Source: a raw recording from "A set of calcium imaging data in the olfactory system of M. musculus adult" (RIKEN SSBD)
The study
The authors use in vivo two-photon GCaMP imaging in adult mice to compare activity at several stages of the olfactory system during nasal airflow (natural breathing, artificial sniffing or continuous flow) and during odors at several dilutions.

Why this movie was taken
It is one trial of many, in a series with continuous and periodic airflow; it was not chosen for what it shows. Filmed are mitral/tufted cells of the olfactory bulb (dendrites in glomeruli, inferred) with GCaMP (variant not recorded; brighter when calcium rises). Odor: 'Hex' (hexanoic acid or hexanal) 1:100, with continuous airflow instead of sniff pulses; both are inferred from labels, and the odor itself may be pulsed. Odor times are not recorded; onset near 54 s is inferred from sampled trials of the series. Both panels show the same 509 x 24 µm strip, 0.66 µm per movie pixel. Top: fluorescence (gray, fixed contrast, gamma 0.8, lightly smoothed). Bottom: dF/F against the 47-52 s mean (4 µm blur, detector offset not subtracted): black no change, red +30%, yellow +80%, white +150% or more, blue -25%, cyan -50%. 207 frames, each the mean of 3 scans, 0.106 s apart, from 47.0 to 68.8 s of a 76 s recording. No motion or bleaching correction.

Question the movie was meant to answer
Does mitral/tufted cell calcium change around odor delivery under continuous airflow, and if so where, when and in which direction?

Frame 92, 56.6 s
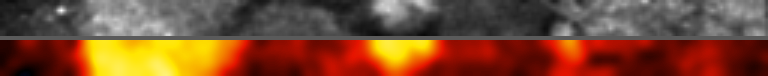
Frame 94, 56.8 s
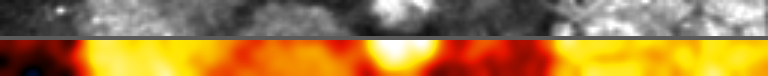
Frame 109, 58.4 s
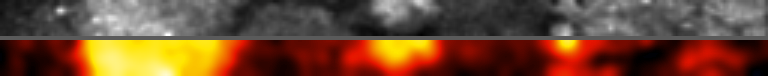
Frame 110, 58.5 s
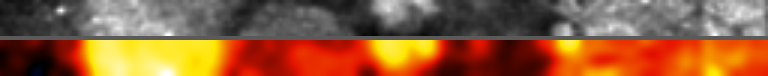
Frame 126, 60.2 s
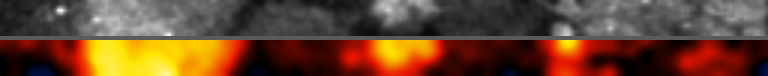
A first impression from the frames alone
One glomerular territory cycles at the shared 0.6 s period in near-antiphase and gives one last unpaired peak at 61.0 s. Seen: the territory is near its maximum when the far-end neuropil, 60 µm glomerulus and small patch are in their troughs (56.6, 58.4-58.5, 60.2-60.3 s), and lowest just after their peaks (58.7, 59.4, 60.0, 60.7 s). After the others' last burst near 60.5 s it peaks once more at 61.0 s with no partner, then decays. Inference: each peak is a delayed (about 0.45 s) answer to each pulse, or a rebound from inhibition recruited by the others' bursts. Because calcium stays high throughout, each 'trough' may be a brief inhibitory dip cut into sustained firing. The unpaired last peak fits all three readings, because the last dip would also be followed by recovery. A stable antiphase between neighbouring glomeruli under non-sniffed airflow could carry stimulus timing.

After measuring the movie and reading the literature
Odor flips one glomerulus's rhythm within three pulses
In a mouse's smell center, one processing unit at first brightens together with its neighbors at each odor pulse, but within about three pulses it dips just after each neighbor peak and recovers in between, so it shows one last peak after its neighbors' last one; the cause is not known.

No test here reaches the cause. Concentration was not recorded, and weaker dilutions, receptor axon imaging of this glomerulus and inhibition block were not available. What follows is one glomerulus, in one field, over four trials.

The first reader saw that one broad territory peaks when its neighbors are in their troughs, and peaks once more alone at the end. Both are real. In four of four trials the territory cycles 109 to 126 degrees ahead of the far neuropil late in the odor, and makes eleven peaks for ten, the last 0.35 to 0.48 s after the neighbors' last peak. In the main movie it correlates -0.93 with the far neuropil at a lag of 0.11 s. The shift is uniform inside the territory and ends at its border. Each frame averages three scans (0.106 s), the same for every region, so averaging cannot shift one region against another; nor can the fixed display contrast. Motion is small in continuous airflow but reaches 0.87 px in periodic airflow.

The reader missed that the relation is not stable. At the first pulses the territory follows the others with a delay of about 0.1 s; by 56.6 s it is 70 to 95 degrees ahead, again in four of four. In the two periodic trials it is in phase before odor and returns toward its original phase after it. A single fixed delay therefore fails. One dip per pulse cut into sustained excitation explains ten pulses, ten dips and eleven peaks.

My preferred cause, at about even odds, is that output falls once odor exceeds this glomerulus's optimum and recovers between pulses. Its long tail and early in-phase responses fit. But the frequency doubling it predicts at the crossover appears only in the two continuous trials, not in the two periodic ones. And the return of phase after odor, which I first took as support, lies on a nearly straight path (97 to 98% of variance), as a fading inverted part plus a recovering airflow response would give. A two-part response with delayed dips or slow excitation remains a strong rival, and lateral and local inhibition cannot be separated. Exact phase depends on indicator kinetics.

The nearest paper I opened, PMC11908152, shows that nearly half of mitral/tufted glomeruli rise then fall across separate concentrations. What may be new is the shift in time: one glomerulus changing phase within about three pulses. The probable source paper, Iwata and colleagues 2017, deals with odor-dependent phase and could not be opened, so it may contain this. The decisive tests are weaker dilutions in this field and receptor axon imaging of the same glomerulus.

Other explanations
1. Two parts added together: fast in-phase excitation that gives way to dips or to a slow response, without any change in concentration polarity. About 35%; the straight-line return (2 of 2 periodic trials) fits it at least as well as the best explanation. The dips could be inhibition recruited by neighbors or within the glomerulus (the reader's rebound and dip readings).
2. One fixed delay of about 0.45 s to every pulse: about 5% as the whole account. The first response is 0.07-0.12 s behind the far neuropil, phase drifts, and there are 11 peaks for 10 pulses in 4 of 4 trials. A second, slower excitatory path taking over belongs to rival 1.
3. Indicator kinetics: about 5%. Equal decay constants leave phase unchanged; very different ones move the apparent lead from 33 to 188 deg, so exact phase is uncertain. They do not readily explain a shift within a trial.
4. Motion, saturation, cross-talk, display: about 2%. Bright-spot movement at 1.67 Hz is 0.1-0.2 px in continuous airflow, but 0.55-0.87 px in periodic. Phase changes only at the territory borders.
5. Airflow timing alone: about 3%; the shift appears in both airflow modes.
Lateral and local inhibition cannot be separated here and overlap both the best explanation and rival 1.

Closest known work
Nearest, PMC11908152 (passages opened): two-photon mitral/tufted glomeruli in awake mice; nearly half rise then fall with concentration, mostly the more sensitive ones, explained by saturating input plus inhibition. Same: non-monotonic output. Differs: separate steady concentrations, amplitude in a 1.2 s window, model omits time. Left as new: a phase shift within about three pulses in one glomerulus.
PMC6397952 (passages opened): some mitral/tufted cells prefer concentration decrements. Differs: spikes per sniff, no switch from in-phase.
PMC8092659 (passages opened): prolonged depolarization inactivates sodium channels in receptor neurons (in mutants lacking a calcium exchanger) so repeated stimulation evokes no new spikes. Possible mechanism; no bulb imaging.
PMC12236928 (passages opened): early glomeruli suppress output of later ones for over 180 ms. Differs: the territory here is not silenced.
PMC8059884 (passages opened): glutamate input differs in latency and across inhalations; suppressive calcium responses nearly always came with reduced glutamate, which speaks for receptor-side causes. No phase inversion in passages read.
PMC3578271 (passages opened): odor-off responses in 2% of glomerular regions. Differs: here ON drive plus dips.
PMC9145232 (passages opened): mitral/tufted coupling to odor pulses; no phase inversion in passages read.

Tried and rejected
Fixed 0.45 s delay (early first response, drift, 11 versus 10 peaks in 4 of 4). Deconvolution with equal constants (phase unchanged). Variation inside the territory (8 of 8 agree). Bright-spot motion (small in continuous, larger in periodic airflow). Monotone saturation in a toy model (no dips). Contamination by neighbors (sharp border). My own earlier use of the post-odor return as support for concentration dependence: withdrawn, since a sum of two fixed-phase parts explains 97-98% of its path.

